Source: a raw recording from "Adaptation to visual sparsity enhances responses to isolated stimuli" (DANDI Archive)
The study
The authors image genetically targeted optic-lobe neurons by two-photon microscopy in living, head-fixed flies viewing light and dark patterns, and ask how ON (brightening) and OFF (darkening) pathways adapt to stimulus sparsity, that is, whether contrast changes are rare and isolated or dense.

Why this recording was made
It is one of many across cell types and flies, not chosen for what it shows. L3 lamina neurons, postsynaptic to photoreceptors, express GCaMP6f (brighter = more calcium; genotype listed as +;UASGC6f_+;0595_+) in a female 2-7 days old. One optical plane. Top: fluorescence. Bottom: difference from each pixel's clip median (grey none, white brighter, black dimmer). The clip is one minute starting 7.2 min into a 15 min recording: 195 frames, each averaging 4 raw frames, about 0.31 s apart at the stated 13 frames/s (the file also carries a conflicting rate of 3). Stimulus identity and times, and scale, are not recorded. Background was subtracted and images smoothed; averaging blurs fast events. Speckle is photon noise; paired black and white edges may be tissue motion, faint stripes stray stimulus light. Bleaching was not corrected. The picture may be rotated or mirrored.

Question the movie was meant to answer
Does L3 calcium fluorescence change during the visual stimulation period, where and when, and can any change be told apart from tissue motion?

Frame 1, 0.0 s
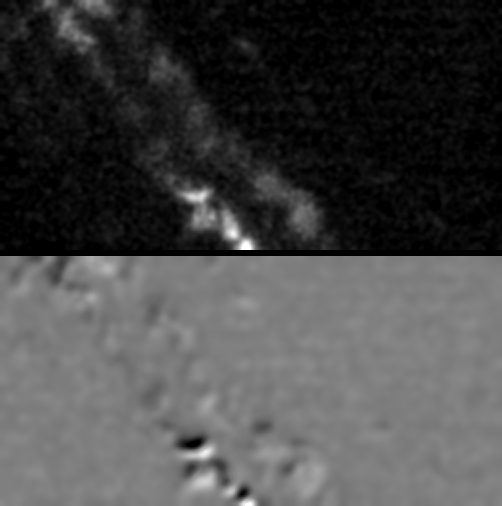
L3 is one of the lamina neurons directly beneath the photoreceptors, with one L3 per column of the eye. In other work, photoreceptors release histamine in light, which opens chloride channels and hyperpolarises L3. Darkening lifts that inhibition, so L3 depolarises, calcium enters its medulla terminals and transmitter release onto OFF-pathway neurons rises. L3 is known for sustained OFF responses that carry luminance as well as contrast (PMC8967382), which makes it a useful place to ask whether adaptation to sparse or dense contrast has begun this early. Here GCaMP6f should brighten with darkening and dim with brightening, though each frame's averaging will blunt fast transients.

The labelled processes form two roughly parallel, patchy bands. L3 axons are known to innervate one medulla layer, M3 (PMC5854465), so one band may be a row of columnar terminals there; the other could be incoming axons or another labelled structure, and the plane does not identify it. The brightest patches, in one stretch of one band, may hold more calcium, but could equally have more indicator or better focus.

The tissue sits slightly off its median position: those patches carry adjacent dark and bright edges in the difference image, as displacement produces. The other band has a softer brightening near its end, also beside dark edges. No calcium response can yet be assigned.

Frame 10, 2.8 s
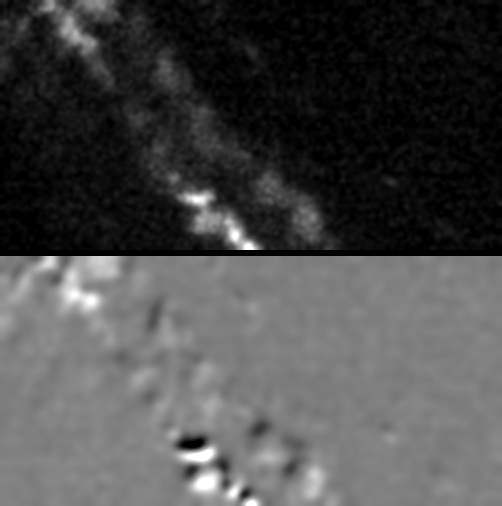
L3 processes along the bright band, most strongly at the far end from the brightest patches, probably take in calcium at 2.8 s. With the displacement allowed for, the far end drifts about 15 to 25% below its median until 2.2 s, then climbs to about 35% above it within 0.6 s. The faint middle patches rise with it, from about 15% below to 12% above, and the brightest stretch gains about 15%. The gain fills whole patches, whereas sideways displacement should leave a matching loss. The paired edges on the brightest patches persist throughout, so the tissue was already offset well before this brightening and moves little during it. The parallel band changes by only a few percent.

If L3 is responding as expected, darkening in the columns these processes serve would have relieved histamine inhibition and let calcium enter. Without stimulus times this is a guess. A small focal shift could also bring more labelled membrane into the plane, and one bright frame cannot show whether the rise lasts or decays as calcium would.

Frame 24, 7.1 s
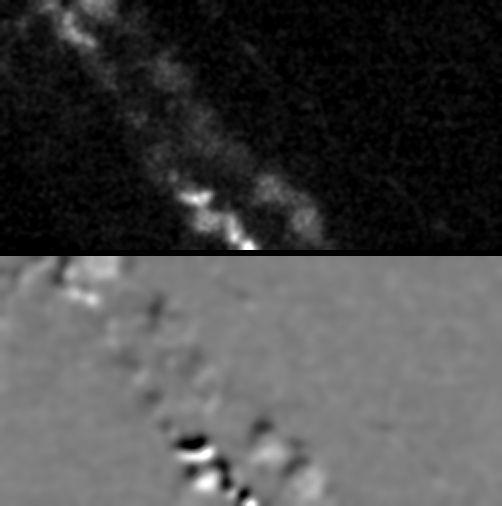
L3 processes at the far end of the bright band probably go through several brief calcium pulses, not one slow decline. The first, about 35% above the far end's median at 2.8 to 3.1 s, is nearly gone there by 3.7 s. Light returns at 4.0 s and fades by 4.6 s, then comes back for single frames at 5.2 s and 6.2 s; at 6.2 s the middle patches join, gaining about 30%. By 7.1 s the far end is close to its median and the middle below its own.

The tissue offset holds nearly steady apart from a small step near 4.0 s, and the parallel band stays within about 5% of its median, so neither a shift of the whole tissue nor a general brightness change explains the later pulses. A local focal change remains possible.

Falls completed within one or two frames fit GCaMP6f's decay once calcium entry stops. In other work L3 terminals follow drifting gratings at 1 Hz (PMC11450186), so a flickering or moving pattern could drive pulses this close together, but without stimulus times neither recovery from darkening nor adaptation can be assigned.

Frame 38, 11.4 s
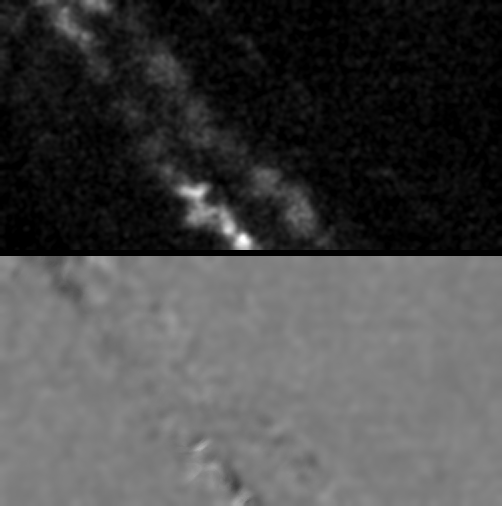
L3 processes in the bright band probably take in calcium twice more before the tissue moves. The far end and middle sit about 10% below their medians around 7.7 to 8.6 s, jump together at 8.9 s (far end about 27%, middle and brightest stretch about 13% above), return to near their medians by 9.5 s and rise again at 10.2 s, with a faint extension along the band. By 10.8 s they are low again. The offset of the tissue is steady through both pulses, so sideways motion does not explain them, though focus could contribute.

Between 10.8 and 11.4 s the whole labelled neuropil then moves. Both bands shift together in the same direction, the patches keep their shapes, and nearly all the paired edges vanish, so the tissue is back near its median position. A calcium change would not relocate both bands. A small brain movement, perhaps from muscle or gut activity, or a mechanical settling could do this. The brightening at the end of the parallel band disappears with the shift, so it was displacement.

Now realigned, the far end sits about 12% below its median, consistent with low calcium between rises.

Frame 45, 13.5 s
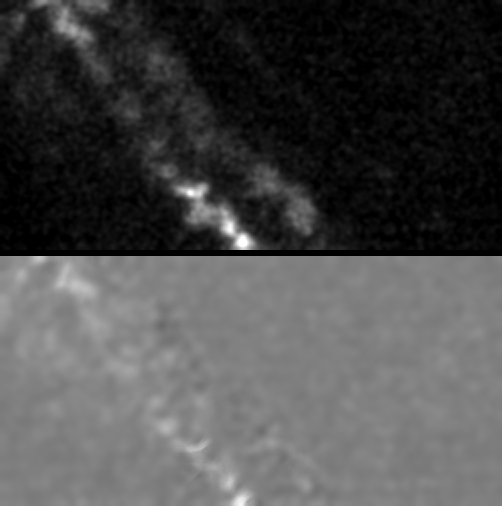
L3 processes along nearly the whole visible length of the bright band probably take in calcium at the end of this interval, and the middle patches now gain as much as the far end. The far end stays about 20 to 28% below its median from 11.7 to 12.9 s, extending the low phase noted before. It begins to brighten at 13.2 s, and by 13.5 s the gain, about 25 to 30%, runs through the faint middle patches and more weakly into the brightest stretch.

The patches stay almost in place, and most gain light without a matching dark edge, so sideways motion cannot explain this. The tissue also jitters between 11.7 and 12.9 s, before the rise. The parallel band barely changes; with a diffuse glow beside the far end, a focal shift remains possible, although the glow could equally be out-of-focus processes responding too.

If this is calcium, many columns may have darkened together, as a broad OFF stimulus would cause, but without stimulus times that is a guess.

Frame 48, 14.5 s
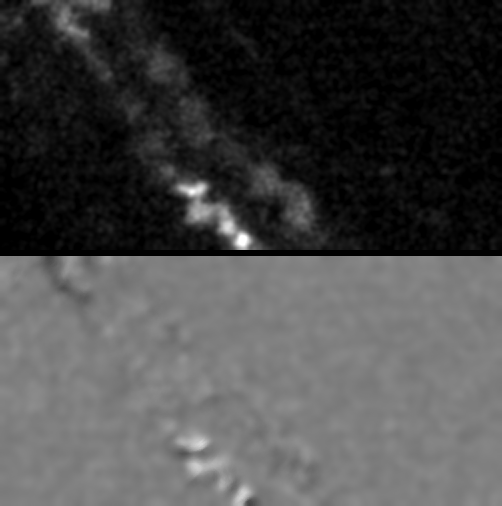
The calcium rise in L3 processes along the bright band probably ends within about 1 s, earliest at its far end. At 13.8 s the gain still follows the band as a narrow, almost continuous line, and the middle is at its peak, about 35% above its median. By 14.2 s the far end is back at its median while the middle keeps about a third of its gain; by 14.5 s the middle is at its median and the far end about 10% below. The brightest stretch stays about 7 to 10% raised. The diffuse glow beside the far end fades by 13.8 s although the band stays bright, which modestly favours calcium in the processes over a focal shift. A fall over one to two frames fits GCaMP6f's decay.

Returning light could have restored histamine inhibition and hyperpolarised these L3 cells, but stimulus times are missing. The one-frame lag between far end and middle, and the longer-lasting brightest stretch, may reflect columns viewing other parts of the pattern.

At 14.5 s the tissue is only slightly displaced: paired edges return on the brightest patches, but the far end's loss is too large to be displacement alone. The parallel band again shows no clear rise.

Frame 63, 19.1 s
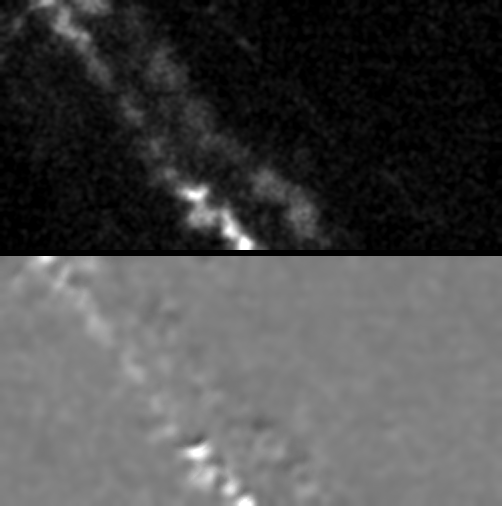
L3 processes along nearly the whole visible bright band probably take in calcium again at 19.1 s, repeating the broad rise of 13.5 s. The gain runs as a narrow line from the far end through the faint middle patches into the brightest stretch, and is largest in the middle, about 30% above its median. It was absent at 18.5 s, when the far end was below its median. A weak, partial brightening there at 17.5 s is too small to count as a response.

The tissue also drifts. By 16.0 s the paired edges on the brightest patches have reversed from 14.5 s, and they stay reversed through 18.5 s. That offset largely persists at 19.1 s, yet these patches now show mostly gain, so displacement alone is a poor explanation. The parallel band shows only mixed edges, which argues against a general brightness change, though a focal shift favouring one band remains possible.

The recurrence strengthens the case for calcium responses shared across columns, perhaps to broad darkening. Recurrence alone cannot establish stimulus locking or adaptation.

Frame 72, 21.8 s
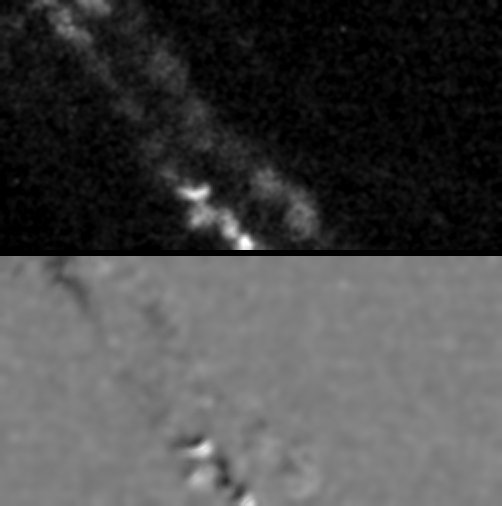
L3 processes along the bright band probably go through a run of calcium rises, then sink to a low. The rise of 19.1 s is mostly gone by 19.7 s. At 20.0 s gain again runs from the far end through the faint middle patches into the brightest stretch. The far end is back at its median by 20.3 s, but the middle only dips and rises again at 20.6 s, to about 30% above its median, with the brightest stretch about 14% up and the far end nearly unchanged. The far end is below its median by 20.9 s while the middle is still about 15% raised. By 21.8 s the far end is about 24% low and the middle about 12% low.

The tissue moves slightly around 20.3 to 20.9 s and returns, but the middle fills without matching losses and the parallel band does not follow, so displacement explains the run poorly; brief focal shifts remain possible.

Alternating darkening and light could drive such repeats. The rise at 20.6 s, seen in the middle and brightest columns but hardly at the far end, suggests that columns are not always driven together, as with a moving or local pattern, but missing stimulus times leave that a guess.

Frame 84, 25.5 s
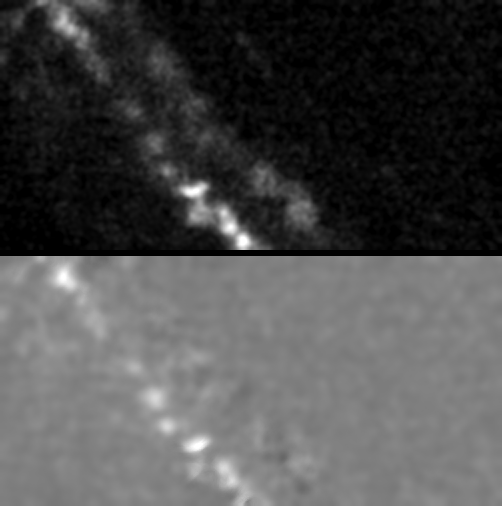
L3 processes along the whole visible bright band probably take in calcium at 25.5 s, after about 4 s of low calcium at the far end, which stays roughly 20% below its median through 24.9 s. The rise is not quite simultaneous. The brightest stretch climbs first, from below its median at 24.3 s to about 12% above it at 25.2 s, joined by the adjoining middle patches while the far end is still low. One frame later the far end gains about 35% and the string of separate middle patches about 50%. The separate patches are probably terminals of neighbouring columns.

This is the clearest rise so far, because the paired edges had shrunk by 23.7 to 24.9 s, the tissue hardly moves during the rise, and the gains fill patches without matching losses. The parallel band gains only about 6%. A focal shift remains possible, as a weak glow returns beside the far end.

Broad darkening after sustained light would explain the quiet period and abrupt rise, and a dark edge sweeping across the columns could explain the lead of the brightest stretch, but stimulus times are missing.

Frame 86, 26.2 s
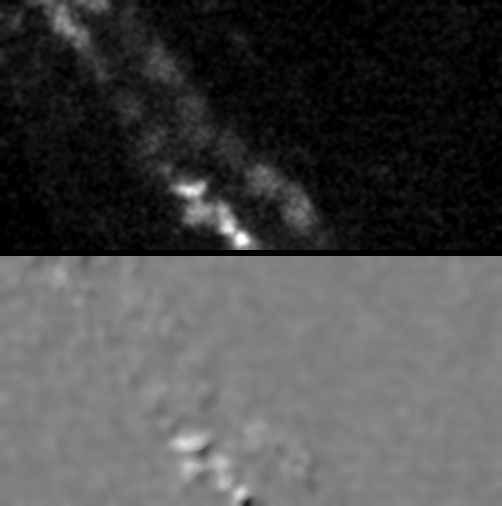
L3 processes along the far end and middle of the bright band probably lose most of their calcium within about 0.6 s, so this rise is also a brief pulse. The fall takes two steps: at 25.8 s the far end and separate middle patches are still raised but clearly weaker, and by 26.2 s the middle is near its median, with only a faint gain at the far end. That pace fits GCaMP6f's decay once calcium entry stops, as renewed histamine inhibition in returning light would cause, though stimulus times are missing.

The brightest stretch stays raised, as after 13.8 s, but its persistence is less certain now. Both bands shift slightly together, and dark edges return beside its patches and weakly along the parallel band. Sideways motion does not explain the middle's fade, because those patches lose their gain without reappearing alongside. The coinciding movement could, however, have carried some processes out of focus.

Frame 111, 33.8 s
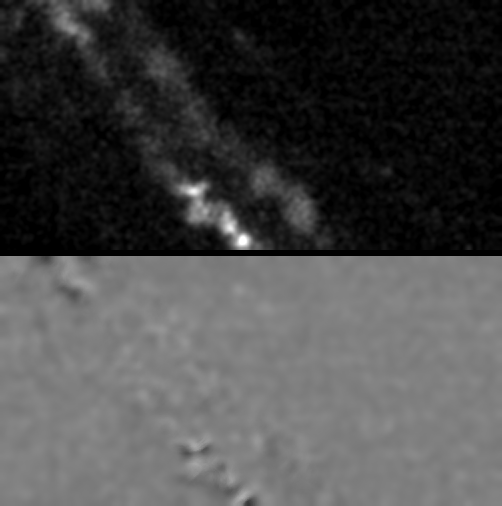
L3 processes along the bright band probably go through a cluster of calcium pulses followed by two isolated ones. A partial recovery at 26.8 s, mainly in the middle, gives way to a low at 27.4 s. The far end and the string of middle patches then brighten at 28.0, 28.6 and 29.2 s, each time by about 20 to 30%, dipping between, and are back near their medians by 29.8 s. The far end and middle stay mostly low until 31.7 s. A single-frame jump at 32.0 s lifts both by about 30%, and another at 33.5 s by about 20%; by 33.8 s both are near their medians again. The brightest stretch joins most clearly at 28.0, 29.2 and 33.5 s, by about 10%, and dims with the others at 29.8 to 31.4 s.

Pulses 0.6 s apart suggest flickering or moving contrast, since L3 terminals follow 1 Hz gratings in other work (PMC11450186), but stimulus times are missing and pulses this short are barely resolved.

From 28.0 s the tissue stays close to its median position during the pulses and the parallel band changes by at most a few percent, so sideways motion explains them poorly. A faint glow beside the far end leaves focus as a rival.

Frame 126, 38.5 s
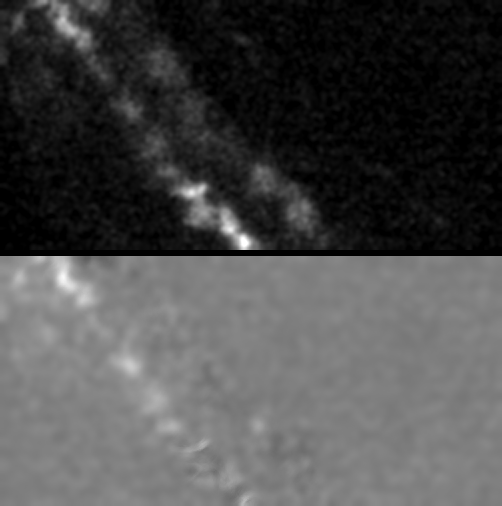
L3 processes along the far end and middle of the bright band probably take in calcium at 35.1 s and then climb to a larger rise at 38.5 s. At 35.1 s both gain a little over 30%, less than 2 s after the pulse at 33.5 s, and are near or below their medians by 35.7 s. From 36.9 s they brighten again and no longer return to their medians: further peaks follow at 37.8 s, about 30%, and 38.5 s, about 40%. One middle patch is the most strongly raised at 38.5 s, nearly 90% above its own median, so columns may differ in calcium entry.

Repeated dark contrast, or darkening that on average persists, could keep calcium between pulses above its earlier lows; without stimulus times this is a guess.

The brightest stretch changes by only about 5%, although it took part in earlier pulses, so this rise is not uniform along the band. The tissue stays near its median position through the climb and the parallel band gains at most about 6%. That argues against overall brightening or sideways motion, but with the faint glow again beside the far end, a focal shift favouring the bright band remains possible.

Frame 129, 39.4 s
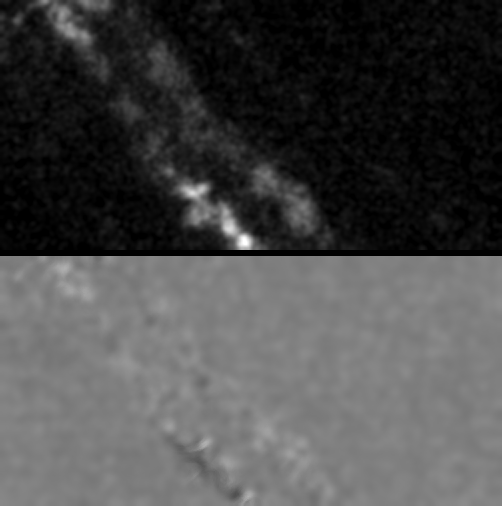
L3 processes along the far end and middle of the bright band probably lose most of the calcium gained at 38.5 s within about 0.9 s, although the far end does not return to its median. The fall is uneven: the far end and most middle patches are about half as raised at 38.8 s, two middle patches partly rebrighten at 39.1 s, and by 39.4 s the middle is near its median while the far end keeps a gain of about 12%. The partial rebound could be renewed calcium entry in a few columns, perhaps from a second, local darkening.

Sideways movement is small here. The dark flank along the brightest stretch at 39.4 s appears with almost no displacement, so it is mostly a real dimming of about 5%, from lower calcium or a change of focus. The parallel band is meanwhile about 7% raised, near the limit of its frame-to-frame noise. A small tilt could favour one band over the other, so focus may have deepened this fall; the weak gain in the parallel band is not good evidence for an opposite calcium response.

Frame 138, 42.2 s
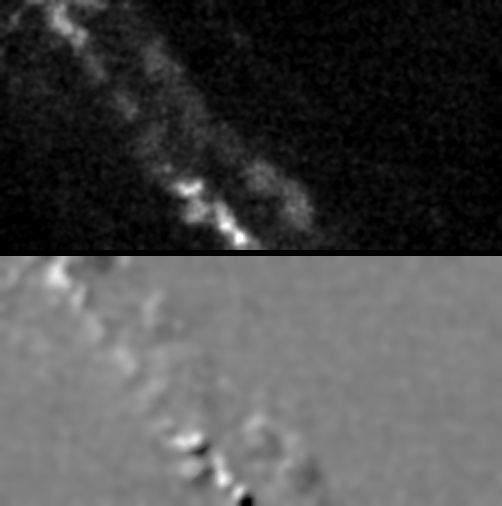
L3 processes at the far end of the bright band probably hold raised calcium throughout this interval, with weaker rises in the middle, while the neuropil drifts. Allowing for displacement, the far end stays about 14 to 26% above its median. The middle patches are about 10% raised at 40.0 s, rise to about 20% at 40.6 to 40.9 s, dip near their medians at 41.2 s and rise again to about 25% at 42.2 s, mostly without matching losses. The brightest stretch behaves differently, falling about 11% below its median at 41.5 s before recovering by 42.2 s.

Both bands shift in the same direction from about 40.3 s, and by 41.2 s paired edges mark the brightest patches, the far end and the parallel band, so much of the contrast at 42.2 s is displacement. The middle's rise from 41.2 to 42.2 s, when the offset is already plain, is not.

Sustained or frequently repeated darkening could keep the far end raised, as L3 is known for sustained responses, but stimulus times are missing. The parallel band shows only mixed edges, and because the tissue is moving, a focal change remains a stronger rival here than at 25.5 s.

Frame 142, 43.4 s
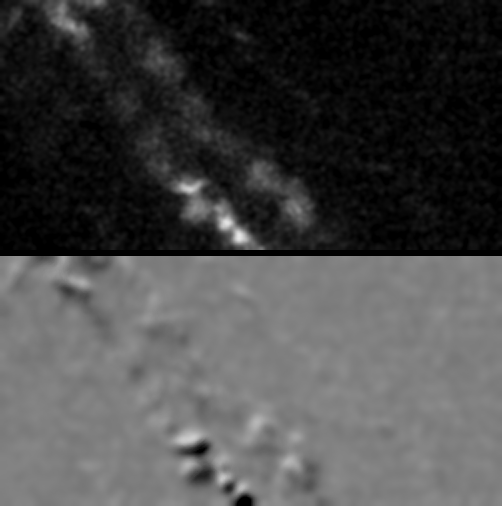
L3 processes along the bright band probably lose the calcium that has kept the far end raised since about 36.9 s. The middle weakens first, at 42.5 s, and partly rebrightens at 42.8 s, while the far end stays about 20% raised. Both then drop within one frame, and by 43.4 s the far end is at its median overall, with dark edges beside it, and the middle about 11% below. The brightest stretch falls too, to about 12% below its median. Renewed histamine inhibition in returning light could do this across columns, but stimulus times are missing.

The tissue moves at the same moment. The paired edges on the brightest patches keep their orientation, but the offset grows by about half between 42.8 and 43.1 s, so their deeper dark flanks are partly displacement. The loss in all three stretches remains when that shift is allowed for, so sideways motion does not account for the fall.

The far end's edges at 43.4 s run opposite to those at 42.2 s, suggesting slight local tissue deformation there. The parallel band drops only about 3%, but a focal change or tilt accompanying the movement remains possible.

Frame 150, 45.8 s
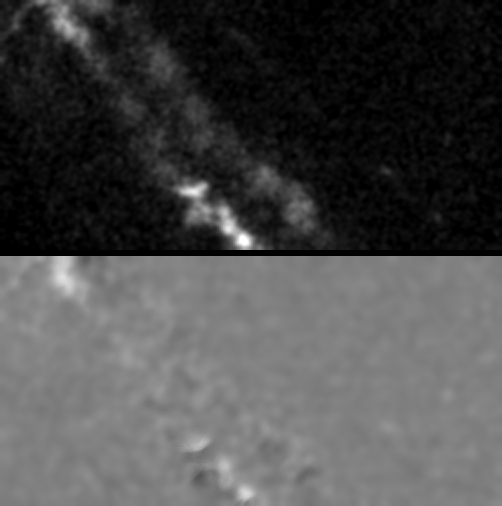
L3 processes at the far end of the bright band probably take in calcium again at 45.8 s, about 2.7 s after the previous raised phase ended. At 45.5 s the far end and middle of the band form a faint line, the middle about 20% below its median; one frame later the far end is about 30% above its median and the middle columns nearest it gain too, while those nearest the brightest stretch only return to their medians. The brightest stretch gains little. Renewed darkening over the far columns could relieve histamine inhibition this abruptly, but stimulus times are missing.

The tissue spends most of the interval settling back: the paired edges on the brightest patches shrink from 43.7 s to 45.5 s, so the rise is easier to separate from displacement than at 42.2 s. A smaller far-end gain at 44.9 s, about 14%, sits beside a dark edge and is less certain.

The end of the parallel band shows no matching rise. A thin process beside the far end also becomes clearer, through calcium or a focal shift, so focus remains a rival.

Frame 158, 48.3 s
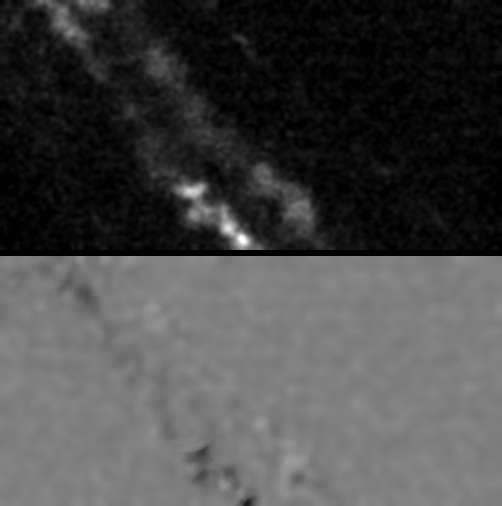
L3 processes along the bright band probably lose the calcium gained at 45.8 s and then stay low, so this was another brief pulse. The far end is already much weaker at 46.2 s. Its remaining gain sits beside a dark edge at 46.8 s, and by 47.1 s a dark line replaces it. A small far-end gain at 47.4 s lies beside dimming and is too mixed to count as a response. By 48.0 to 48.3 s the low runs as a thin, nearly continuous line from the far end through the middle columns to the edge of the brightest stretch, as if histamine inhibition held these L3 cells hyperpolarised together in sustained light. Stimulus times are missing, so this is a guess.

Movement contributes: paired edges sharpen on the brightest patches from 46.2 s and stay variable, so dimming there is uncertain. The middle dims without a clear matching gain alongside, which displacement explains less well. Parts of the parallel band brighten faintly, however, so a tilt or focal shift favouring that band could deepen the low.

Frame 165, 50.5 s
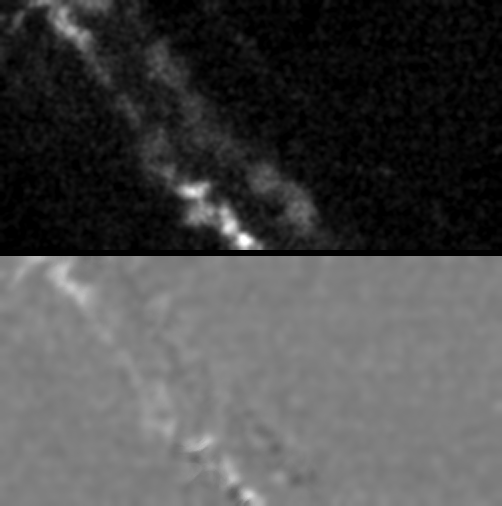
L3 processes in the bright band probably go through two calcium pulses about 0.9 s apart as the low ends. The far end and middle columns are still nearly 20% below their medians at 48.9 s and lift toward them by 49.2 s. At 49.5 s the far end jumps to about 24% above its median and the brightest stretch gains about 7%, while the middle only reaches its median; one frame later all have fallen back. At 50.5 s gain runs more broadly, about 20 to 25% in the far end and middle columns and more weakly into the brightest stretch. Darkening after sustained light, first over some columns and then over most, could produce this, but stimulus times are missing.

The tissue hardly moves sideways through both pulses, and the far end and middle fill without matching losses, so displacement explains them poorly. The end of the parallel band dims by a few percent at 50.5 s, within its noise, which is too little to show that a tilt has moved light from one band to the other. The thin process beside the far end reappears, so a focal shift is not excluded.

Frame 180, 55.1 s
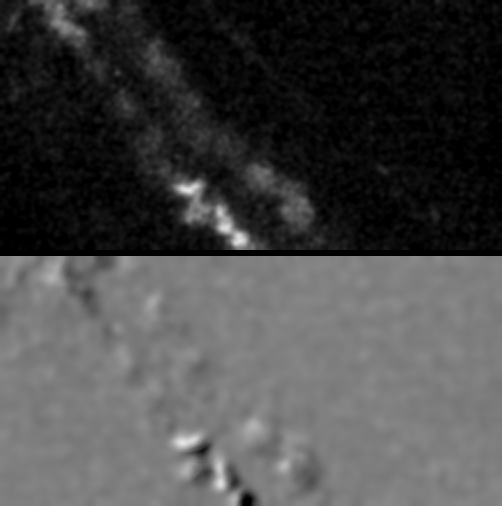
L3 processes along the bright band probably complete one calcium pulse and go through two more. The first is still strong at 51.1 s in the far end, nearly 30% above its median, though patchier in the middle, and is gone by 52.0 s. At 52.6 s the far end and middle jump by more than 30% with the brightest stretch about 10% up; they fall by 52.9 s and rise again at 53.5 to 53.8 s, to more than 40%, along the whole visible band. By 54.5 s both are near their medians, and by 55.1 s the middle is about 14% and the far end about 5% below. Repeated darkening could drive these pulses, but their uneven spacing suggests no fixed rhythm and stimulus times are missing.

Until 53.5 s the tissue holds nearly still, so the pulses are not sideways motion, and the parallel band gains at most about 5%, which makes a general brightness change unlikely.

The tissue then moves: by 55.1 s paired edges run the same way in both bands, so displacement and falling calcium both contribute to the far end's dark flank, and a change of focus with the movement may have deepened the last fall.

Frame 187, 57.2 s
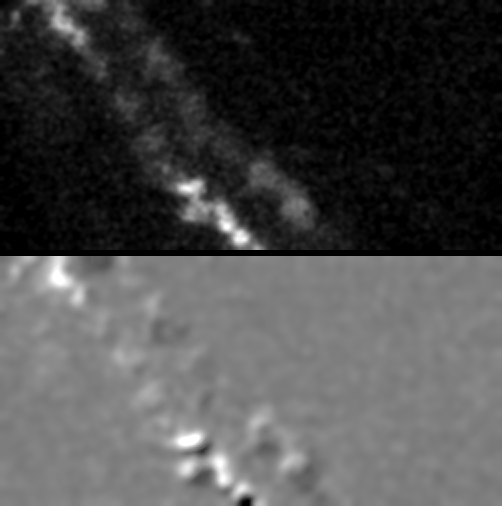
L3 processes along nearly the whole visible bright band probably take in calcium again at 57.2 s, about 3.4 s after the peak at 53.8 s. The far end and middle columns sit below their medians through 56.0 s, the middle by about 20%. The brightest stretch starts the rise: it and an adjoining middle patch gain weakly from 56.6 s, and by 56.9 s it is about 15% above its median when the far end has gained only about 10%. One frame later the far end fills strongly, to about 43%, and the separate middle patches rise with it to about 27%. Renewed darkening could recruit these columns, and a moving dark edge could explain the lead, but stimulus times are missing.

The paired edges on the brightest patches keep their orientation throughout while their bright sides strengthen, so the rise occurs at a persisting offset that changes little in size, and the far end's dark flank disappears without realignment.

The parallel band keeps mixed edges and gains only about 4%, and a faint glow appears beside the bright band, so a focal shift or tilt remains possible.

